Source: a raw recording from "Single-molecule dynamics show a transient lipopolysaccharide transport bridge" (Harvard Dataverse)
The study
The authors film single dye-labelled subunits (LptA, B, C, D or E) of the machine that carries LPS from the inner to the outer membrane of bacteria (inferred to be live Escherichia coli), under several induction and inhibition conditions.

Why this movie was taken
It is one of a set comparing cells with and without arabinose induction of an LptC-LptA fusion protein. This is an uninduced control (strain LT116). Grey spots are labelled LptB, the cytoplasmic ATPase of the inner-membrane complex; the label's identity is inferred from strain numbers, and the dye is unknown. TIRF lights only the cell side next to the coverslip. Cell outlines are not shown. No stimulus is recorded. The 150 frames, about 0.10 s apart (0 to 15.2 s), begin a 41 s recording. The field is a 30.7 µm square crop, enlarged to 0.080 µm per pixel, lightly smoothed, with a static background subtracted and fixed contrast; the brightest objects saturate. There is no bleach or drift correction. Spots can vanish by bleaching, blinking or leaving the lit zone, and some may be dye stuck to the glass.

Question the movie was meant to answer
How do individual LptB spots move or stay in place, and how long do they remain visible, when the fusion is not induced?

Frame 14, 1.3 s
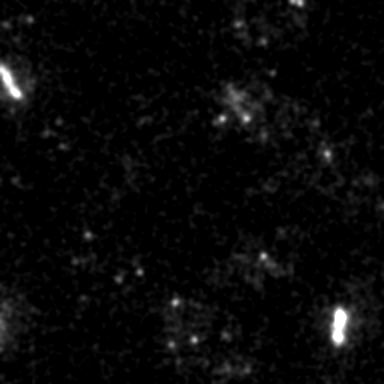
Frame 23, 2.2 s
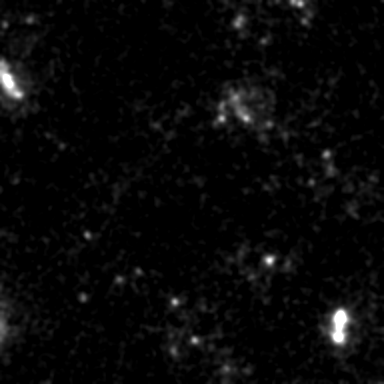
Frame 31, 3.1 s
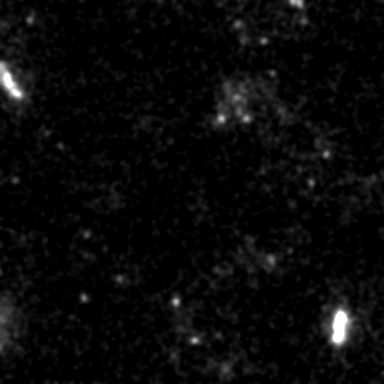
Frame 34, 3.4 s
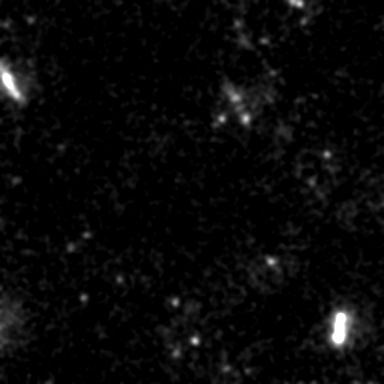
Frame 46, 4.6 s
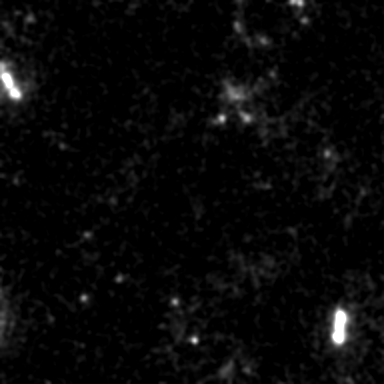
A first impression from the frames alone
LptB returns to two discrete sites in one cell-like haze, after dark gaps of several seconds. Seen: read by eye from the close-ups, the focus at 7.2-7.3 s lies within about 0.1 µm of the first focus at 1.3 s, and faint foci at 8.7-10.4 s sit within about 0.2-0.3 µm of it. The bright focus at 12.8-13.1 s lies within about 0.1-0.3 µm of the other site, used from 5.1 to 8.1 s. The notes treat the 7.2 s and 12.8 s foci as new events and do not link them to these sites. Inference: the cell may have a few preferred places where LptB stops, such as clustered LptD/E or LptA bridges refilled by different complexes. The rival is one parked dye per site with long dark states. The creeping of each focus by 0.2-0.4 µm fits a small domain better than one rigid anchor.

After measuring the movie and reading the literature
Repeat LptB spots sit in two neighbouring cells
Glowing LptB spots reappeared near two earlier positions after several dark seconds, but the two positions lie in different, side-by-side bacteria, and chance or a dye switching back on could explain both returns without any special docking site.

The decisive tests of a docking site (dye dark times in fixed cells, an outer-membrane label, the remaining 26 s of the recording) could not be run. What follows is limited to two places in one 15 s excerpt.

LptB is the motor subunit that drives LPS out of the inner membrane. Spots that kept returning to the same two places in a cell might mark fixed points where transport bridges form. Both returns are there, 2 of 2, but they are not in one cell. Averaging the movie resolves several rods side by side, and in 52 dark frames the line joining the places dips clearly between them. In single frames, faint neighbouring cells merge into one haze, which explains the first reading. Averaging could not create the dip, though projection can overlay cells, and the owner of place B is unsettled.

Place A is not held. The first spot moves 1.10 µm down its rod. After about 3 s of darkness, a bright spot shows for two frames 0.22 µm from the early position, then a half-as-bright spot lingers for about 3 s. Rod A is only 2.1 µm long, so a random later spot falls within 0.25 µm of the travelled path 73% of the time, or of its start about 20%. Return of the same diffusing molecule is unlikely (8% at the measured mobility), so a second molecule is more likely.

Place B has a true parked phase: 1.9 s within about 0.02 µm. The spot then wanders and vanishes. The spot 4.6 s later is 0.37 µm from the parked position but 0.02 µm from the last wandering position. One molecule lighting up again fits this, as does luck; it does not particularly suggest return to a dock.

Similar dark-gap returns occur in 3 of 3 other movies opened. Random placement in the same cells explains 1 in the uninduced outlined movie (0.5-0.7 expected) but only 0.5-0.8 of the 3 in the induced one, so a mild excess there counts against pure chance. It also counts against me that my off-cell control failed: the three returns I first called off-cell lie in or beside cell clusters. Blinking is therefore inferred, not shown, in this dataset.

Loss and return of dye-labelled molecules in thin E. coli cells is described for another protein (PMC11301680). The source paper could not be opened, and the part of its record read says nothing about reused sites. Seen: two returns, in separate cell outlines, one after a parked phase. Untested: cause, same molecule or not, and partner proteins. I give a reused docking patch about 5-7%.

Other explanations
1. Same molecule, long dark state, at B (about 35%; included in the best explanation). For: frames 126-128 are 0.02 µm from frames 78-80, with similar brightness. Against: it was moving when it vanished, few localisations, and no clean off-cell case of a dark-gap return.
2. Reused domain or anchor, such as LptD/E clusters refilled by different complexes (about 7%). For: the parked phase at B; the dim lingering spot at A's end; the slight excess in one outlined movie, 3 versus 0.5-0.8. Against: A leaves; B's later spot returns to where the spot had wandered, not to where it was parked; no excess in the other outlined movie; no outer-membrane label.
3. Cell ends or overlaps collect spots in projection (about 25% contributing). Both places are near rod ends and another rod ends at A.
4. Dye stuck to the glass beneath a cell (about 8%). For: lone off-cell spots are common. Against: spots at both places move.
5. Drift as the cause of the creeping: rejected, 0.06 µm by frame 75.

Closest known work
Nearest opened: PMC11301680 (passages). In live E. coli, TMR dye on HaloTag switches repeatedly between bright and dark, and mobile molecules in thin bacterial cells are lost transiently and reappear several times. Same: loss and return of a spot in one cell. Different: MutS, known dyes. Nothing is left as new beyond two anecdotal returns of LptB.
PMC12684252 (opened, passages): inner-membrane LacY in E. coli diffuses at 0.2-0.3 µm2/s; faster than the apparent 0.07 here.
PMC11898776 (opened, passages): cites the source for Lpt bridge detection and follows bulk LPS transport with labelled lectin; no single LptB.
PMC12498426 (opened, passages): bridge-domain contacts called transient; in vitro.
PMC13742822 (opened, short text, no match). PMC8727689 (abstract in search only): Lpt complex stability by bulk methods.
PMC10842706 (source): not openable; by title it deals with transient bridges.

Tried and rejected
Drift as cause of creeping: too small before frame 100. Haze as one cell: rejected.
First count of returns: 3 versus 1.2 and 17 versus 3.2 in the two outlined movies, above the null in the second; set aside because it includes static spots that flickered. Dark-gap version with the same rule applied to the null: 1 versus 0.5-0.7 and 3 versus 0.5-0.8.
Off-cell returns as evidence of blinking (3 cases): withdrawn after looking at each; all lie in or next to cell clusters or haze. With a looser cell mask, 0 of 13 off-cell events remain in one movie and 1 of 20 in the other, that one doubtful.
Signals at control positions stay low, so detections are not noise. Six literature searches found no report of reused LptB sites.

